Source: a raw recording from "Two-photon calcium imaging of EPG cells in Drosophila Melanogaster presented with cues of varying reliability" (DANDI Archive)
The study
The authors image EPG neurons, the head-direction (compass) cells of the Drosophila central complex, in head-fixed flies walking on an air-supported ball. They ask how cue reliability shapes the head-direction signal, and how cues are combined and learned. EPG axons tile the protocerebral bridge, a handlebar-shaped row of glomeruli; each half maps the full circle of directions.

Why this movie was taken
It is one of many recordings across flies and cue conditions. Here a bright stripe and wind are presented together, both in closed loop (moving with the fly's own turns). Adult female, fly 36, 60D05/GCaMP7f. The bridge runs across the frame. Top: GCaMP7f fluorescence, brighter with calcium. Bottom: same view, rise above each pixel's 20th percentile; leftover brain movement also shows. Each frame is the mean of 12 planes and 3 volumes, about 0.33 s apart, 0 to 59.49 s; rotated 90 degrees, motion-corrected in plane, smoothed, fixed contrast. Depth is lost; left-right orientation and scale are unknown. The excerpt had the most turning of three random stretches. Ball heading, sampled every 1.5 s and not shown: nearly constant until 16.5 s, large turns about 18-24 s and 30-36 s, nearly constant about 37-57 s, turning again at the end.

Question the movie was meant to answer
Where along the bridge is EPG activity, and does its position or strength change over time or with the fly's turning?

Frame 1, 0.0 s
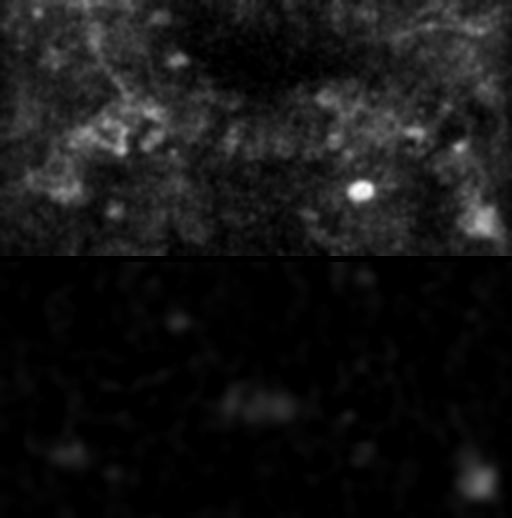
The EPG neurons hold the fly's sense of heading as a local bump of activity. From other work, each EPG has its dendrites in one wedge of the ellipsoid body and sends an axon to a glomerulus of the protocerebral bridge. Recurrent excitation and broad inhibition, partly from Delta7 neurons in the bridge, keep a single bump alive. PEN neurons push it round when the fly turns, and inhibitory ring neurons carrying visual and wind cues anchor it to the world. Because each half of the bridge maps the whole circle, one heading appears as two peaks, about half a bridge apart. The experiment asks whether this pair holds its place while the fly keeps its heading, shifts as it turns with stripe and wind, and changes in strength.

At the start, the rise in GCaMP7f calcium is strongest at the outer end of one half, with weaker rises at the middle of the bridge and the opposite outer end. Outermost and innermost glomeruli represent neighbouring headings, so this fits one bump near the wrap-around point rather than three separate signals. The bright round body below the bridge scarcely rises above its baseline, so it is probably a steadily fluorescent cell body or neurite, not the bump.

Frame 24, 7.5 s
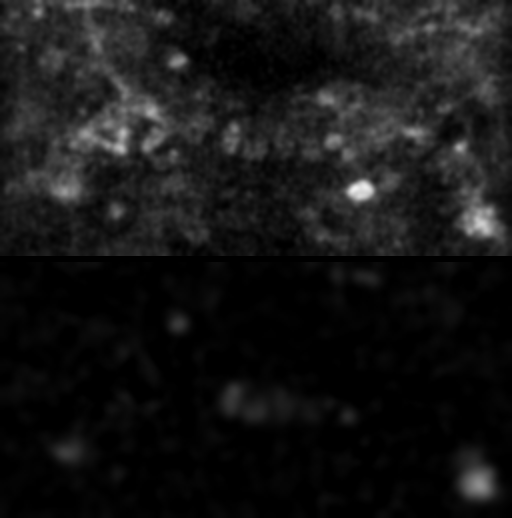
The EPG network holds its bump in place while the ball heading stays nearly constant: GCaMP7f calcium remains strongest at the same outer end, with weaker rises at the middle and opposite outer end. GCaMP7f signals fade within about a second or so once firing stops, so this persistence probably reflects ongoing EPG firing, sustained by recurrent excitation and steady stripe and wind input.

The bump's strength is less stable than its position. Calcium climbs to a high near 3.9 s, sinks at the outer end and middle together by 6.2 s, then partly recovers at both by 7.5 s. That shared rise and fall supports one bump read out at several glomeruli. The small spot above the bridge dims less, which argues against a uniform brightness change, though brain movement in depth could contribute. In other work, bump amplitude varies with movement and cue reliability; changing walking speed is a possible cause here, but is not shown.

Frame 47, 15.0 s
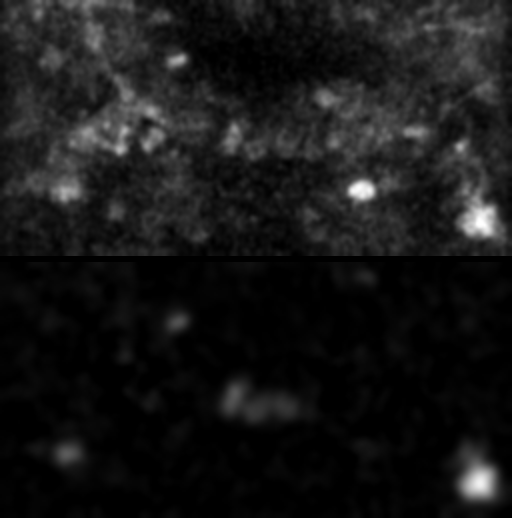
The EPG network keeps its heading bump in place while its strength sags and then rebounds. GCaMP7f calcium at the strongest outer end falls by 11.1 s, stays low at 12.4 s, recovers by 13.7 s and is much stronger by 15.0 s. Ball heading is nearly constant, so strength is changing without a matching turn. The steady body below the bridge and the small spot above change far less, arguing against a global brightness change.

The bump returns to the same glomeruli, so its position was probably kept by residual recurrent activity, re-anchored by the stripe and wind, or both. Greater excitatory drive, perhaps with walking or arousal, could explain the rebound.

The glomeruli may not dim quite together: at 11.1 s the strongest outer end and one edge of the middle group fade most, and both return by 13.7 s, before the opposite outer end. That fits paired peaks half a bridge apart, perhaps with a slight wobble around the wrap-around point, but these signals are faint.

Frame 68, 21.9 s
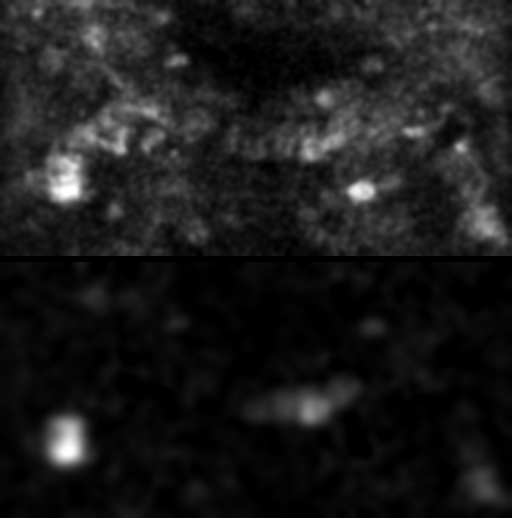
The EPG network now moves its heading bump along the bridge, around the time the ball begins its large turns (about 18 s). The bump first steps one way by about 30 degrees, matching the roughly 30 degrees the ball has turned by 18 s: by 18.3 s GCaMP7f calcium strengthens at the dominant outer end and spreads inward, concentrates in one middle glomerulus, and disappears from the opposite outer end. It then reverses. From 19.0-19.6 s calcium rises strongly at that opposite end, and by 21.9 s it has spread inward there, while the middle peak has shifted across the midline and the original end has faded.

Both halves shift in the same direction and exchange activity between outer and inner glomeruli, as expected of one bump crossing the wrap-around point. The steady body below the bridge hardly changes, arguing against brain movement.

Between 19.3 and 21.6 s the bump is broad, shared by the four innermost glomeruli and both outer ends, and its centre moves little. The ball meanwhile reads +126 degrees at 19.5 s and -208 at 21.0 s, yet the glomeruli for the far side of the circle stay nearly dark. The reversal fits an opposite turn, but the compass does not follow most of this fast swing, or the ball reading is unreliable there. Stripe and wind inputs may hold the bump against PEN drive; the movie cannot separate them.

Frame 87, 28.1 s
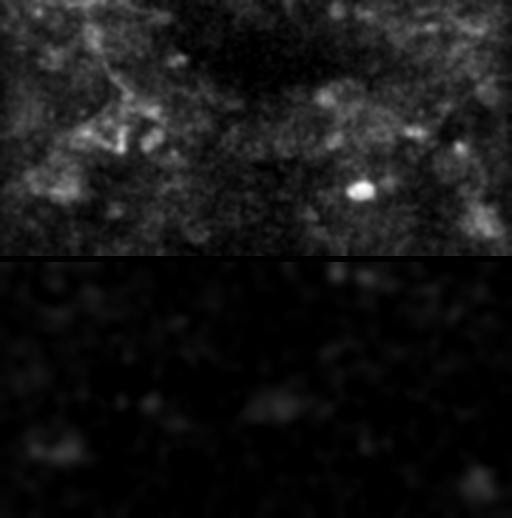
The EPG network carries its bump a little further, brings it back, then lets it weaken. By 22.9 s GCaMP7f calcium has recruited the next glomerulus inward from the active outer end, while the middle peak moves farther past the midline and the original end falls silent. The bump then sits about 100 degrees from where it began, close to the ball's heading at 22.5 s once whole turns are discounted, so compass and ball agree again. From 23.9 s both peaks retreat together: activity contracts to the outermost glomerulus, the middle peak slides back toward the midline, and by 26.1 s the original end is faintly active again. This return of roughly 45-50 degrees follows a reversed turn: the ball comes back by 60 degrees between 22.5 and 24.0 s.

Strength drops sharply between 23.9 and 24.8 s, as the large turns end, and by 28.1 s all three sites are faint. The steady body below the bridge stays bright, so bleaching or focus loss is unlikely. Reduced movement-related drive, including PEN input, could explain the decline. The residual peaks suggest a weakened rather than lost heading signal; a slight inward spread at 27.1 s, with no turn, is too weak to interpret.

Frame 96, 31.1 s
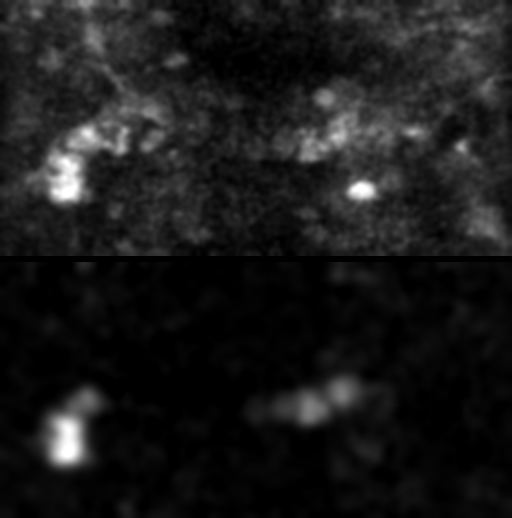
The EPG network revives its weakened bump and moves it as the ball's second period of large turns begins (about 30 s). GCaMP7f calcium stays faint at both outer ends and the middle until 29.1 s, begins rising at the outer end farther from the steady body by 29.4 s, and is strong there by 30.1 s. Meanwhile, the middle peak sharpens and shifts past the midline, and the opposite outer end falls silent.

By 30.7-31.1 s the next glomerulus inward joins the active end, and a second glomerulus farther from the midline joins the middle group. This matched stepping in both halves indicates a bump rotating away from the wrap-around point, while the body's steady signal argues against brain movement.

Turning probably restores PEN drive that both pushes and strengthens the bump, though renewed walking or arousal could raise its strength. Glomeruli behind the leading edge stay bright, perhaps through continued firing or slow calcium decay, so the bump may look wider than its firing.

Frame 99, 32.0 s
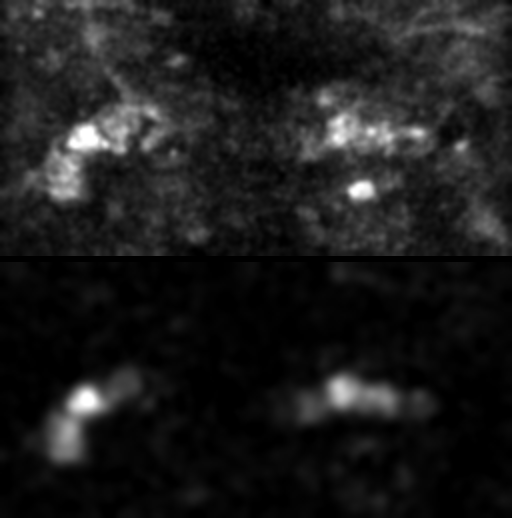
The EPG network is rotating its bump farther from the wrap-around point, handing the peak on by about one glomerulus in under a second. At the active outer end, GCaMP7f calcium drops sharply in the outermost site by 31.4 s while the next glomerulus inward gains; that neighbour is the peak by 32.0 s, and a third, farther inward, is faintly recruited. In the other half, activity fades nearest the midline, the peak settles one glomerulus farther out, and two more beyond it begin to rise. The matched shift again supports one bump, and it happens within the second period of large turns.

Peak calcium at the outer end dips at 31.4-31.7 s and recovers by 32.0 s, probably because two glomeruli share the bump mid-step rather than because the network weakens. Since eight glomeruli per side span the circle, one step is roughly 45 degrees. PEN drive is the likely push, with stripe and wind input contributing. The trailing glomeruli remain partly bright, consistent with lingering calcium or a broad bump.

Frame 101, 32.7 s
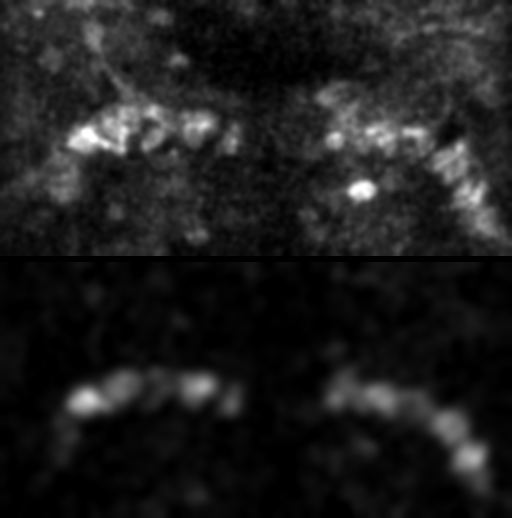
The EPG network speeds its bump round the ring, so each half of the bridge now carries a new leading peak and the fading trace of the old one. At 32.4 s GCaMP7f calcium is still highest at the earlier positions, but is spreading ahead of them through successive glomeruli. By 32.7 s the leading peak is about three glomeruli on in both halves: toward the midline in one, toward the outer end in the other. The outermost glomerulus where this turn began has nearly faded, while the previous peaks persist, dimmer.

The glomeruli between old and new peaks stay fainter than either. The bump probably swept past too quickly to load them with much calcium, while slow decay keeps the old sites bright. That implies over 100 degrees in under a second, plausible for a fast turn with strong PEN drive. A cue-driven jump, with two bumps briefly competing, remains possible, though the spread at 32.4 s favours a sweep.

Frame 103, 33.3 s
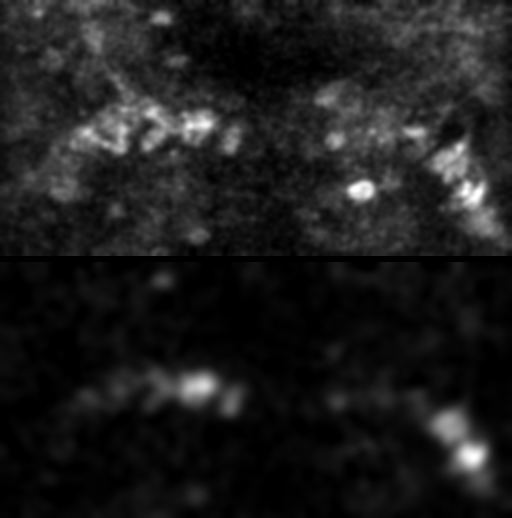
The EPG network has consolidated its heading bump at the new position, and the trace of the old one is dying away. In both halves the peaks that led at 32.7 s stay in the same glomeruli through 33.0 and 33.3 s. GCaMP7f calcium rises somewhat there while it falls at the old sites, to roughly half by 33.0 s and nearly to background by 33.3 s. The two old peaks fade together, as expected if one bump has left both.

The old glomeruli have probably stopped firing, with calcium decaying in the indicator's sub-second range, helped by broad inhibition from the new bump. This favours lingering calcium over two lasting bumps, but a brief competition after a jump would end the same way.

The bump has paused for about 0.6 s within the large-turn period, so the fast turn may have stopped briefly, though heading is sampled too coarsely to confirm it. Moderate activity in neighbouring glomeruli suggests the bump's normal width is re-forming around the peak.

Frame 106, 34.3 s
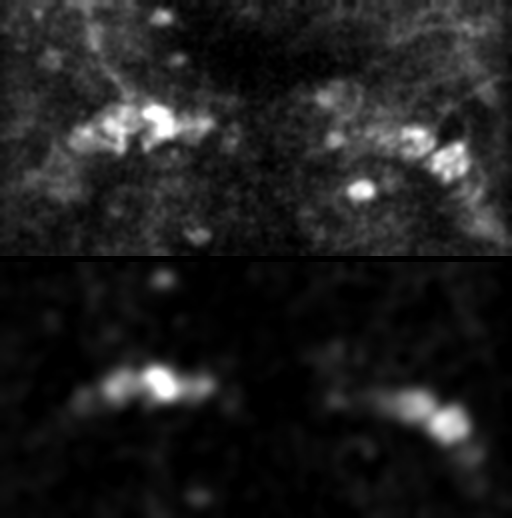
The EPG network reverses its bump, walking it back toward the heading it left during the fast turn. In both halves GCaMP7f calcium retraces the earlier path: away from the midline in one, inward from the outer end in the other. The half nearer the steady body hands its peak to the next glomerulus by 33.7 s; the other half is evenly split at 34.0 s and has switched by 34.3 s, when further glomeruli ahead are also rising. The lag fits known anatomy, since ellipsoid-body wedges alternate between the two bridge halves, so their headings interleave.

The step of about one glomerulus, roughly 45 degrees in a second, is slower than the outward sweep, probably because an opposite turn engages the other set of PEN neurons. Glomeruli that stayed dim between the peaks at 32.7 s now brighten strongly, so their earlier dimness was not poor labelling; brief passage remains likely, though a jump is not excluded.

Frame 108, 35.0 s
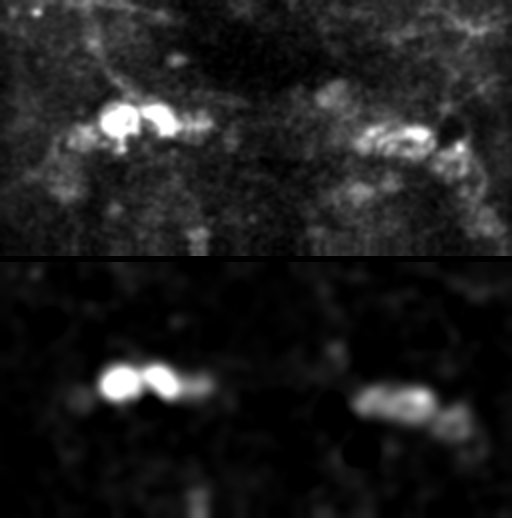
The EPG network keeps rotating its bump back along the reversed path, by roughly another glomerulus. In the half nearer the steady body, GCaMP7f calcium passes to the next glomerulus toward the midline by 34.6 s, and by 35.0 s a further one has joined while the old peak fades. In the other half, the next glomerulus outward climbs through 34.6 s and by 35.0 s at least matches the old peak, which stays bright. The same half leads again, as expected from interleaved headings and a turn that continues in one direction, with PEN drive the likely push.

Strength is harder to judge at 35.0 s. The "steady" body suddenly dims and the small spot above the bridge disappears, so the brain probably moved, perhaps in depth. That could contribute to the growing imbalance between halves. It does not explain the rotation, which was clear in both halves at 34.6 s, while the body was still bright.

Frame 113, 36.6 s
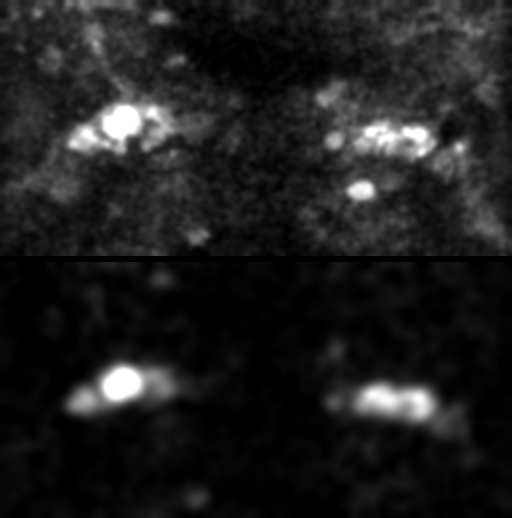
The EPG network finishes its return rotation slowly, easing its bump on by about half a glomerulus (roughly 25 degrees) in 1.6 s as the second period of large turns ends. In the half farther from the steady body, GCaMP7f calcium begins rising in the next glomerulus outward by 35.6 s, while the trailing neighbour fades, leaving one dominant peak by 36.6 s. In the other half, the trailing outer glomerulus fades from 36.0 s and the one nearer the midline grows until it matches the old peak. The matched drift supports one bump still moving the same way, and the ball's heading changes only slightly over this period.

The trailing glomeruli dim over more than a second, longer than indicator decay alone should take, so their firing probably declines gradually as weaker PEN drive nudges the bump along.

The body below the bridge has mostly recovered by 35.3 s and fully by 35.6 s, so the brain movement was transient. The inward recruitment in the half with that body wavers at 35.3 s but is present again at 35.6 s, with the brain back in place, so it reflects the bump rather than the movement.

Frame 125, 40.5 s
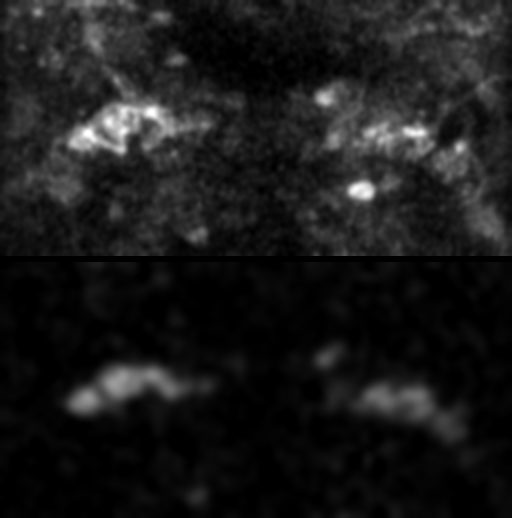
The EPG network holds its bump at the heading reached after the turns, wavers by about 10 degrees, and then loses strength. At 36.9-37.3 s GCaMP7f calcium rises in the trailing neighbours in both halves, and by 37.6-37.9 s the leading neighbours are strong again, while the main peaks stay in the same glomeruli. This is at most a small backward slip and recovery.

The peaks decline from about 38.6 s and fall most sharply between 39.9 and 40.5 s, by nearly half in both halves. The flanking glomeruli fall with them, by roughly a third to a half, so the bump loses height almost as a whole and is only slightly broader. The steady body dims repeatedly between 37.9 and 39.9 s, most at 39.2 s, marking brain movement, but it is bright at 40.5 s, so the final loss is probably neural.

With ball heading nearly constant from about 37 s, PEN drive has probably fallen, while recurrent activity and stripe and wind input keep the position. In other work, EPG bump height, but not width, varies with turning speed (PMC5440168), so reduced walking, turning or arousal is a likely cause.

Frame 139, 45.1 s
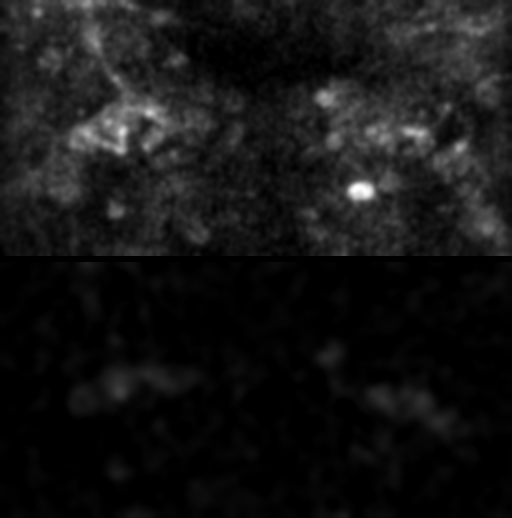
The EPG network lets its bump fade in place to little above baseline, while ball heading stays nearly constant. In both halves GCaMP7f calcium sinks in the same glomeruli to about half by 43.5 s, recovers partly around 44.1 s, then halves again by 44.8-45.1 s. A decline over several seconds outlasts indicator decay, so EPG firing itself is probably weakening; the last drop is fast enough to reflect firing nearly stopping.

By 42.2-43.5 s the flanks have faded more than the peak, most clearly in the half farther from the steady body. The bump therefore re-sharpens as it weakens, which gives little support to a heading signal that is spreading out through uncertainty. Falling excitatory drive, perhaps with the fly standing still, fits better, though walking speed is not shown.

The steady body stays bright, arguing against bleaching or a large depth shift. The faint residue still marks the same region, so heading may be held weakly.

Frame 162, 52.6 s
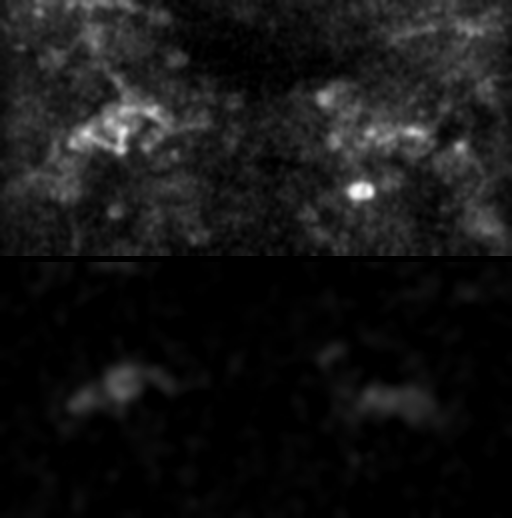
The EPG network revives its faded bump at the same heading, then for about 2.5 s activates a second heading as well, loses most of both, and settles back into a weak, fluctuating bump, all while ball heading stays within 2 degrees. GCaMP7f calcium returns by 46.4 s to the glomeruli that held it before the fade. From 46.7 s it also rises about two to three glomeruli away, toward the midline in the half farther from the steady body and toward the outer end in the other, and at 47.1-47.4 s these sites outshine or match the original ones. They are the glomeruli that carried the bump after the fast sweep near 33 s. The originals stay active, so the ring briefly carries two peaks, more than 90 degrees apart, rather than completing a rotation.

The ball does not turn at 46.5, 48.0 or 49.5 s and the steady body stays bright, so neither a sampled turn nor brain movement explains the second peak. With calcium so low, weak inhibition may let the network drift toward a recent heading, or the cues may briefly support two; both are guesses.

Calcium is almost gone at 49.0-49.4 s, yet by 50.0 s it is back at the original glomeruli, where it stays, waxing and waning, through 52.6 s. Heading therefore survives two near-losses of amplitude, held weakly or restored by stripe and wind. Fluctuating walking or arousal may set the strength.

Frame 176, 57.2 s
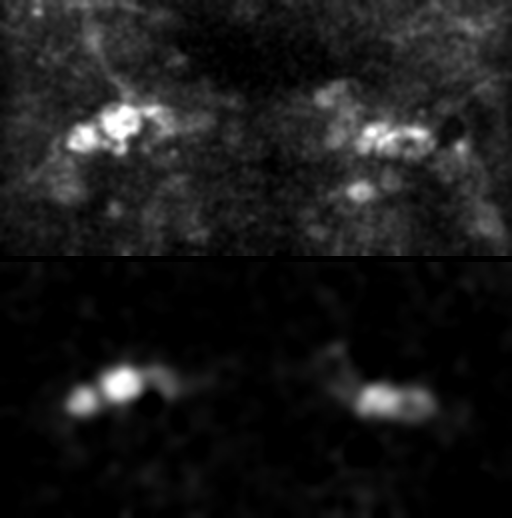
The EPG network keeps its bump at the same heading and strengthens it in two stages, the second coming just as the constant-heading period ends (about 57 s). GCaMP7f calcium rises in both halves by 53.3 s, wavers at moderate strength through 56.5 s, then climbs steeply by 57.2 s in glomeruli that were already active. Position therefore still survives large swings in amplitude.

In the half with the steady body, the glomerulus nearer the midline now outshines its outer neighbour, whereas the other half keeps its peak in place. This is at most a fraction of a step, not a clear rotation.

As at about 30 s, strength rises near the onset of turning, probably because walking or turning adds excitatory drive, including from PEN neurons; arousal remains possible. The body below the bridge dims at 57.2 s, so brain movement may alter the size of the rise and the balance between neighbours, although a uniform brightness increase cannot explain it.

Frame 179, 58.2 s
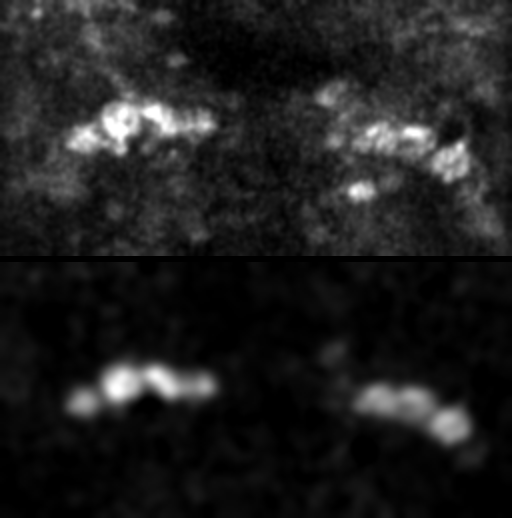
The EPG network strengthens its bump in place, then suddenly begins rotating it, as expected with the ball turning again. GCaMP7f calcium climbs in the established glomeruli through 57.5-57.9 s. By 58.2 s the old peaks have dimmed and activity reaches about two glomeruli ahead of them: toward the midline in the half farther from the steady body, toward the outer end in the other. This matched shift supports one moving bump, in the same direction as the fast sweep near 32.7 s, back toward that heading.

The leading edge advances in about 0.3 s, so PEN drive is probably strong. Old, intermediate and leading glomeruli are all bright, probably through lingering calcium and averaging within the frame. The filled intermediate sites favour a sweep over a jump, although they were already partly active. The steady body dims further at 57.9 s and returns by 58.2 s, so brain movement may affect peak strength and the slight midline-ward lean at 57.9 s, but it does not readily explain the matched recruitment.

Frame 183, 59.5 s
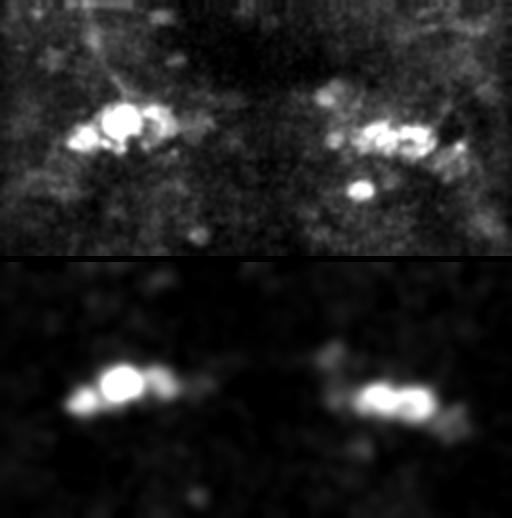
The EPG network completes only a short excursion, then reverses its bump toward the heading it held before the turn. Through 58.5-58.8 s, GCaMP7f calcium drains from the old glomeruli and concentrates about one glomerulus midline-ward in the half farther from the steady body and about two toward the outer end in the other. Read across both halves, the bump has moved about 50-55 degrees from its position at 57.5 s, close to the 50 degrees the ball turns between 57.0 and 58.5 s. The unequal steps fit the interleaved headings of the two halves.

By 59.2 s activity is flowing back in both halves, and by 59.5 s it is strongest at the earlier glomeruli while the excursion sites fade. This return, a little under 50 degrees in about 0.7 s, suggests an opposite turn engaging the other PEN set, with stripe and wind probably helping. The last heading sample is at 58.5 s, so the reversal itself cannot be checked against the ball.

The returning bump is somewhat stronger than during the excursion, although the steady body stays bright throughout. Added walking or turning drive may explain that, with residual calcium contributing.

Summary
EPG neurons carry heading as one calcium bump, read out as paired peaks in the two halves of the bridge (PMC5440168). From other work, recurrent excitation and inhibition maintain it, PEN neurons rotate it and ring-neuron input anchors it to cues.

The bump began near the wrap-around point, at both outer ends and the middle, and kept its place to 15 s while its strength waxed and waned. From about 18 to 26 s it stepped one way, reversed past its start and came back, then weakened by 28.1 s. It revived at 29.4-30.1 s, rotated away and swept about three glomeruli by 32.7 s. It paused, then walked partway back from 33.7 to 36.6 s. It kept that heading until about 57 s, although calcium nearly vanished at 45.1 and 49.0 s and a second peak appeared between 46.7 and 49 s. It strengthened at 57.2 s, made an excursion of about 50-55 degrees at 58.2-58.8 s, and was strong again at the held glomeruli by 59.5 s.

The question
EPG activity occupies matched sites in both halves, and both its position and strength change. Position follows the ball. Taking eight glomeruli per half as the full circle, bump and ball heading keep a nearly fixed offset, within 30 degrees at 34 of the 40 heading samples, many of them while the fly held one heading. The clearest matches are the first step at 18 s, the return at 22.5-24 s, the new heading from 34.5 s and the 50-degree excursion at 58.5 s. The offset breaks down badly at 19.5, 21.0 and 31.5 s, all within fast turning, and agreement returns by the next samples. Samples 1.5 s apart cannot give the exact lag. Strength also changes without turning (11-15 s, 40-53 s), so turning alone does not explain it. Walking speed is unknown, and the stripe and wind contributions cannot be separated.

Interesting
1. The compass misses part of the fastest turns, then agrees again. At 19.5-21.0 s the ball swings by over 300 degrees while the bump barely moves; at 31.5 s the bump is about 100 degrees out, and the sweep at 32.4-32.7 s restores the match. Slow updating followed by cue re-anchoring would explain both, but so would faulty ball readings. I am moderately confident of the mismatch, less so of its cause. Heading sampled at the imaging rate, and the same turns with the cues off, would test this and show whether the sweep, whose intermediate sites stayed dim, was a jump.

2. Heading survives near-loss of the bump, and a second heading can appear without a turn. Calcium returned to the previous glomeruli at 46.4 and 50.0 s. Between, at 47.1-48.7 s, a second peak lay more than 90 degrees away in both halves, at the site used near 33 s, while ball heading stayed constant at every sample. I am confident of the second peak, though it is weak. Removing both cues during low-amplitude periods, with walking speed recorded, would show whether memory or cues restore the bump.

3. Small spots outside the bridge may be heading-tuned. One above and one below it rise and fall with the glomeruli active near 33-36 s (correlations about 0.8 and 0.7), while the bright body does not. They could be EPG cell bodies or neurites. A third spot, bright at 0.0 s, faded to half and never recovered, so it may have bleached or drifted. My confidence is moderate for the first two. Unprojected planes and photoactivation would test it.

